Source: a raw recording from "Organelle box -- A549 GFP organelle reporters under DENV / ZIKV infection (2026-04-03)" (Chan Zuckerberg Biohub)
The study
Live A549 human lung adenocarcinoma cells, each well carrying one GFP-tagged organelle marker out of six, were imaged in 3D every 6 h on a spinning-disk confocal, either uninfected (two replicate wells) or infected with dengue or Zika virus.

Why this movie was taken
It is one of nine fields from the dengue well (C3) with this marker; Zika (D3) and uninfected (A3, B3) wells were filmed for comparison. The field was not chosen for what it shows and may be uneventful. Left: GFP-tagged PNPLA2, a marker for lipid droplets, as a maximum projection that may not span the cells' whole depth (gamma 0.7, fixed contrast; the brightest parts can saturate). Right: label-free phase, one plane. Four frames, at 0, 6, 12 and 18 h after the first; filming began a few hours after virus was added (exact time and dose not given). 0.352 µm per pixel. No channel reports which cells are infected. Cells can move, divide or detach unseen between frames. Bleaching, drift and focus are not corrected. Fields of one well may overlap and are not independent replicates.

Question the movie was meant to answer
Do the PNPLA2 signal and the cells' number, shape or position change over 18 h in a dengue-exposed well, and if so, how?

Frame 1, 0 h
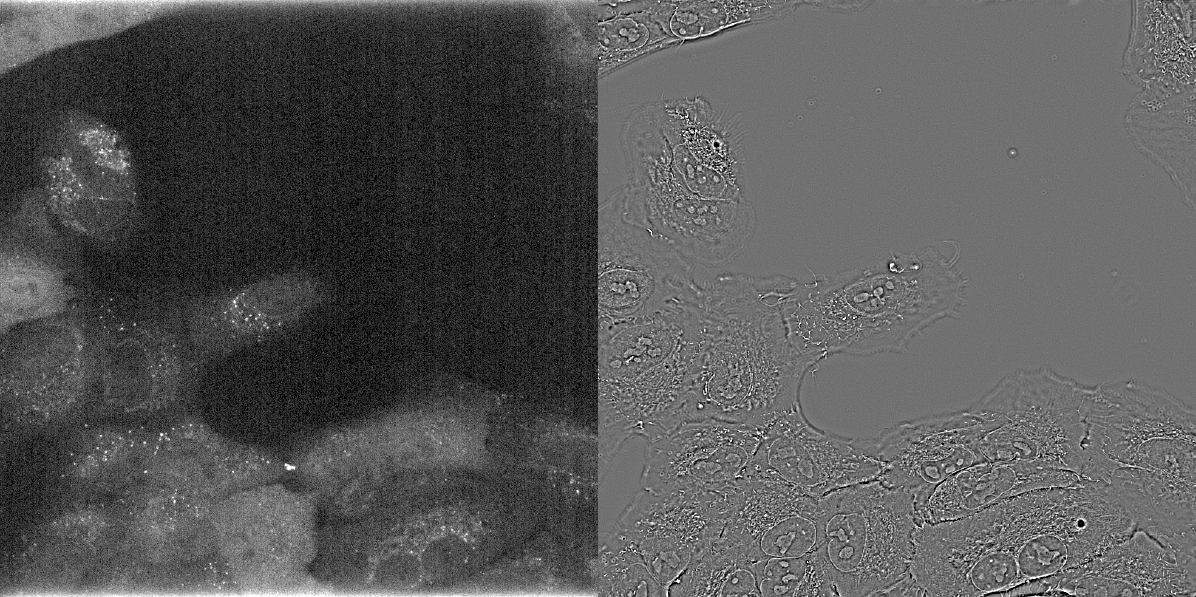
These A549 cells carry GFP on PNPLA2 (ATGL), the lipase that takes the first fatty acid off stored triglyceride. It moves between a cytosolic/membrane pool and lipid droplet surfaces, so puncta probably mark lipase-coated droplets, while haze reports the unbound pool; neither measures lipid content or lipase activity directly. The puncta tend to coincide with refractile granules in phase, which fits droplets. In other work, dengue capsid binds droplets (PMC2760139), and reports differ on their fate: more droplets in some cell types, loss through lipophagy that feeds fatty acid oxidation and replication in others (PMC11051834). The movie asks whether the marker's distribution and the cell layer change over 18 h of exposure.

At this start, hours after virus addition, the cells look healthy: they are flat and spread, with clear nuclei and nucleoli, and none is obviously rounding up. They form a patchy sheet around a large cell-free space, nearly half of the field, where one cell extends a broad lamella from the sheet and a small group near the upper left sits almost apart, fringed with fine filopodia or retraction fibres. PNPLA2 already varies between neighbours: that small group, the protruding cell and a large binucleate cell deep in the lower sheet hold clustered puncta beside their nuclei, whereas several others along the lower sheet are mostly diffuse. Differences in expression, droplet load or cell thickness could explain this, and nothing here identifies infected cells. The intense spot at one cell junction is far brighter than the puncta and may be an aggregate or debris.

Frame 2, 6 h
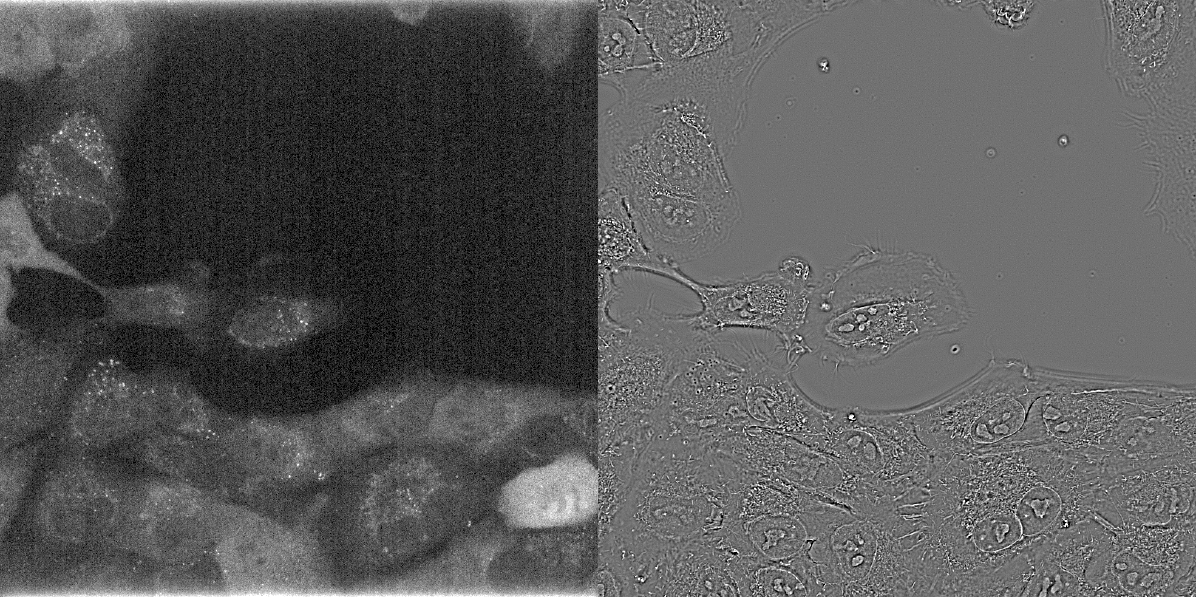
The cell layer is rearranging by migration, while PNPLA2 puncta hold up in the cells that can be followed. At the upper left, cells spread a thin lamella into the cell-free space, while a hole opens at the left of the sheet, leaving a stretched cell joined to its neighbour by a taut strand. Fine fibres lie across the hole, probably left on the substrate as the edges withdrew. The protruding cell is probably the one now fanned out and detached from the sheet. Along the lower margin the edge has become a smooth, straight-to-concave line, probably under actomyosin tension.

Puncta persist around the nuclei in the upper-left pair and in what looks like the same binucleate cell in the lower sheet, so the droplet-bound pool is not broadly lost there. Across the whole field resolved bright puncta are about a quarter fewer, but three uninfected fields lose 9 to 46% in the same interval, so the dip is not a sign of dengue. The very bright, diffuse cell at the right is still flat in phase; it probably moved in as a high expresser, though induction during the gap is possible. The junction spot has gone, favouring debris. One rounded, granular cell at the top could be mitotic or dying. Uninfected cells also migrate and close gaps, so none of this specifically indicates dengue.

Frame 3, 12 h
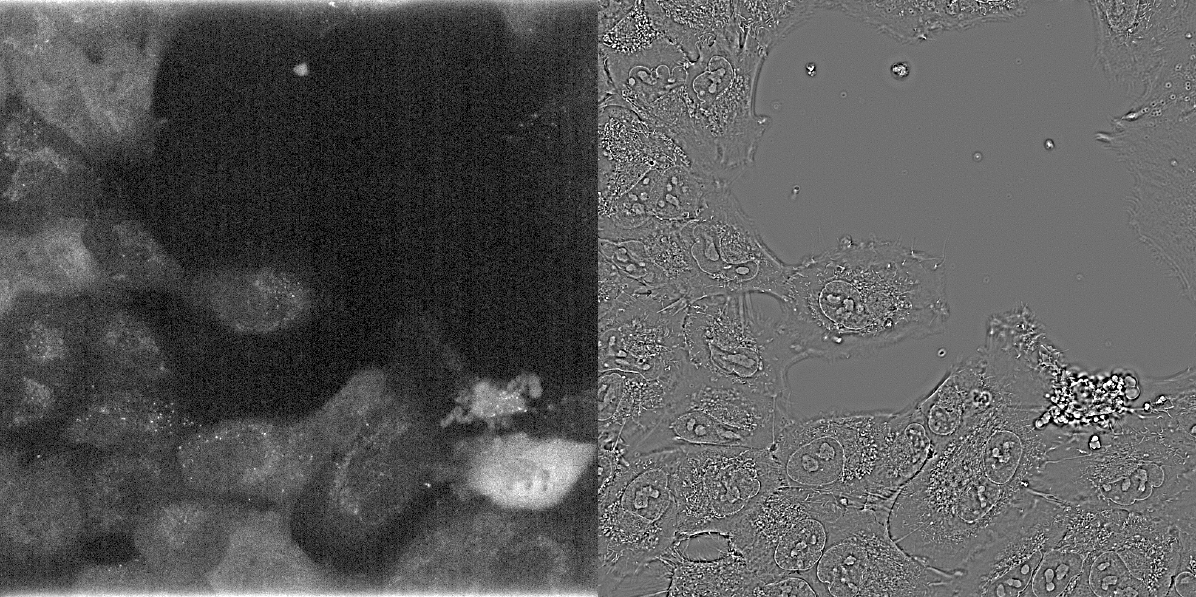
The sheet is closing its gaps by migration, while one cell on its lower margin has probably died. A compact cluster of blebs and vesicles about 30 µm across now sits there, looking like apoptotic fragmentation. Its strong PNPLA2 signal probably reflects marker concentrated in a shrunken, thickened body rather than new lipase, and it could also have drifted in and settled. One death cannot be assigned to dengue, because uninfected cultures lose cells too. The highly expressing neighbour remains spread and mostly diffuse, so high marker level is not itself a sign of dying.

Cells have filled the hole at the left, and the fanned-out cell has rejoined the sheet there, enclosing a pocket whose lower edge is still smooth. Further along, the margin has broken into protrusions, suggesting that crawling has overcome its tension there. Deep in the lower sheet a small oval gap has opened with fibres across its floor, so cells are also pulling apart locally.

PNPLA2 puncta are fewer in the rejoined cell and in the probable binucleate cell, and fainter in the rejoined one, but persist in others. Lipase leaving droplets or droplet consumption could explain this; so could focus or bleaching.

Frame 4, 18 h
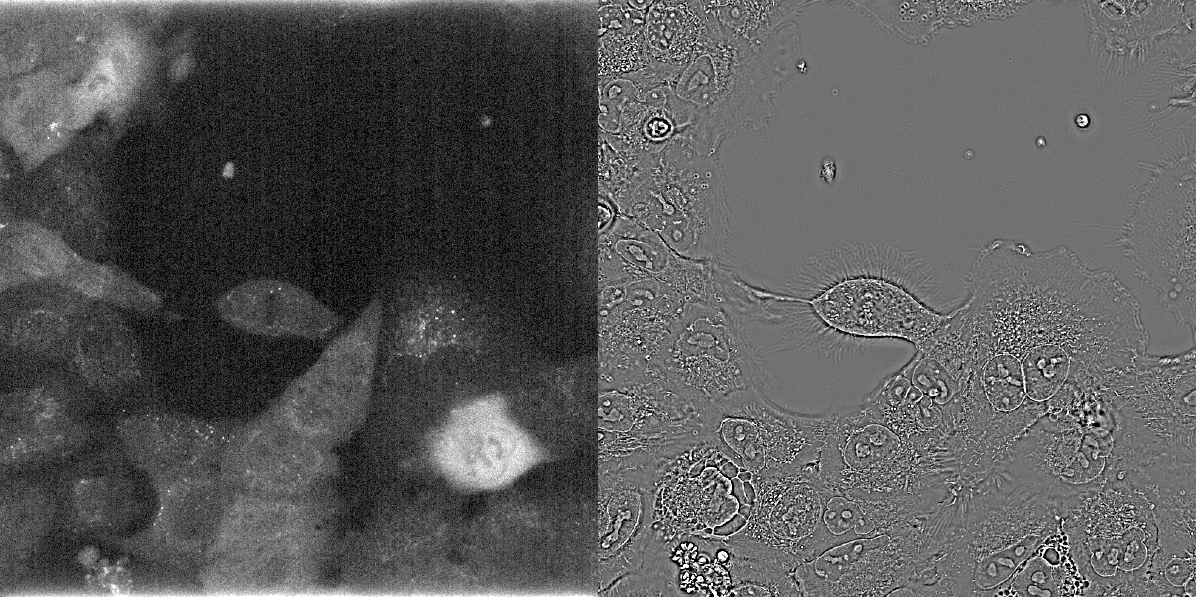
A cell is dividing at the sheet's edge while its neighbours keep migrating. The cell that had rejoined the sheet has probably entered mitosis: its body has drawn in to a lens shape, its nuclear outline and nucleoli are gone, and a granular bar about 9 µm long stands across its middle and excludes PNPLA2, as a metaphase chromosome plate would. The fine fibres radiating from its flanks are then mitotic retraction fibres, which keep cells attached after most focal adhesions disassemble at mitotic entry (PMC9106588); tethers still hold both ends. A similar bar appears in a fibre-fringed cell in an uninfected well, so this is ordinary proliferation.

Beside it, a binucleate cell spreads a broad lamella into the open space, over or near where the fragmenting cell lay. It holds bright perinuclear PNPLA2 puncta against weak haze, while the dividing cell has few and its pointed neighbour is mostly diffuse. The droplet-bound pool therefore varies by cell. Resolved puncta across the field are now about half their starting number, but uninfected fields lose nearly as much. The bright expresser remains spread, and a second bright, diffuse area has appeared at the upper left.

The fragmented body has largely gone, perhaps detached or engulfed, leaving some refractile remnants over the bright expresser. A new bleb cluster with strong signal lies at the lower left, and small round refractile bodies lie at the upper left: probably further deaths, though drifted remains are possible. Next to the new cluster, a cell is bordered on one side by a crescent of large, marker-poor compartments, either vacuoles or a gap it has retracted from, bridged by fibres. Stress, engulfment or infection could contribute; none can be assigned to dengue.

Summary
PNPLA2 moves between a diffuse pool and lipid droplet surfaces, where it starts triglyceride breakdown. Its puncta therefore probably report lipase-coated droplets, not lipid amount or activity. At 0 h these A549 cells form a flat, patchy sheet around a cell-free space; some hold perinuclear puncta and others are mostly diffuse. By 6 h cells have spread a lamella into the space, a hole has opened at the left, and the lower margin has become smooth, probably under tension. A bright, diffuse expresser has appeared and remains spread through 18 h. By 12 h the hole is filled, the fanned-out cell has rejoined the sheet, and a blebbed body suggests one death; puncta are fewer in some cells. At 18 h the rejoined cell is probably in metaphase, with a marker-excluding plate and retraction fibres, while a binucleate cell with bright puncta spreads into the space. A second bleb cluster lies beside a cell bordered by a crescent of marker-poor compartments. Migration dominates, with at least one probable division and scattered probable deaths among living neighbours.

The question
This movie answers it partly. Cell shape and position clearly change: the hole opens and fills (6 and 12 h), the margin remodels, and the cell-free share of the field falls from about 46% to 30% (approximate). Three uninfected fields also close their gaps. Net cell number is unclear, because cells cross the field edges and can divide or detach between frames. Two bleb clusters (12 and 18 h) suggest local deaths without general loss of the sheet. No bleb cluster that large appeared in three uninfected or two other dengue fields, so they may be incidental and are too few to compare.

Resolved bright PNPLA2 puncta fall steadily, from 139 to 104, 92 and 70 per field, although cell cover grows and the average cell signal stays about level. Two other dengue fields fall by 43 and 53%, and the three uninfected fields by 38 to 46%, so most of the decline comes with culture time or imaging: droplet use, crowding, focus and bleaching are all possible. These few fields show no clear dengue effect; a modest effect, or one confined to infected cells, which are unmarked, could be hidden.

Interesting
1. A binucleate cell deep in the lower sheet at 0 and 6 h may be the one at the free edge at 18 h. If so, it lost puncta by 12 h and at 18 h held about as few, but brighter ones. That could be fewer, larger droplets, more lipase on each, or a thinner cell with less haze. Identity: moderate confidence; cause: low. Frequent full-depth imaging with a neutral-lipid dye would test this.

2. The cell with the crescent at 18 h has a nucleus and granular cytoplasm on one side and large compartments with weak marker on the other. They could be vacuoles, or a gap left by retraction and bridged by fibres: an uninfected field shows a similar marker-poor, fibre-spanned crescent around a contracted cell, and a fibre-floored gap lay close by at 12 h. Engulfed remains are less likely but possible. The appearance is clear, the cause uncertain. Membrane and lysosome dyes, a fluid-phase tracer and dengue antigen staining would separate these.

3. The bright expresser has signal over its nucleus, with dark nucleoli at 6, 12 and 18 h, and few resolved puncta. The dark nucleoli suggest that marker is inside the nucleus rather than only above and below it. Excess marker may exceed droplet binding sites and enter the nucleus, or cleaved GFP may do so. Few of its pixels saturate, but its haze could still hide puncta. The pattern is clear, the explanation weak. Single planes, a GFP blot and oleate loading would test it.

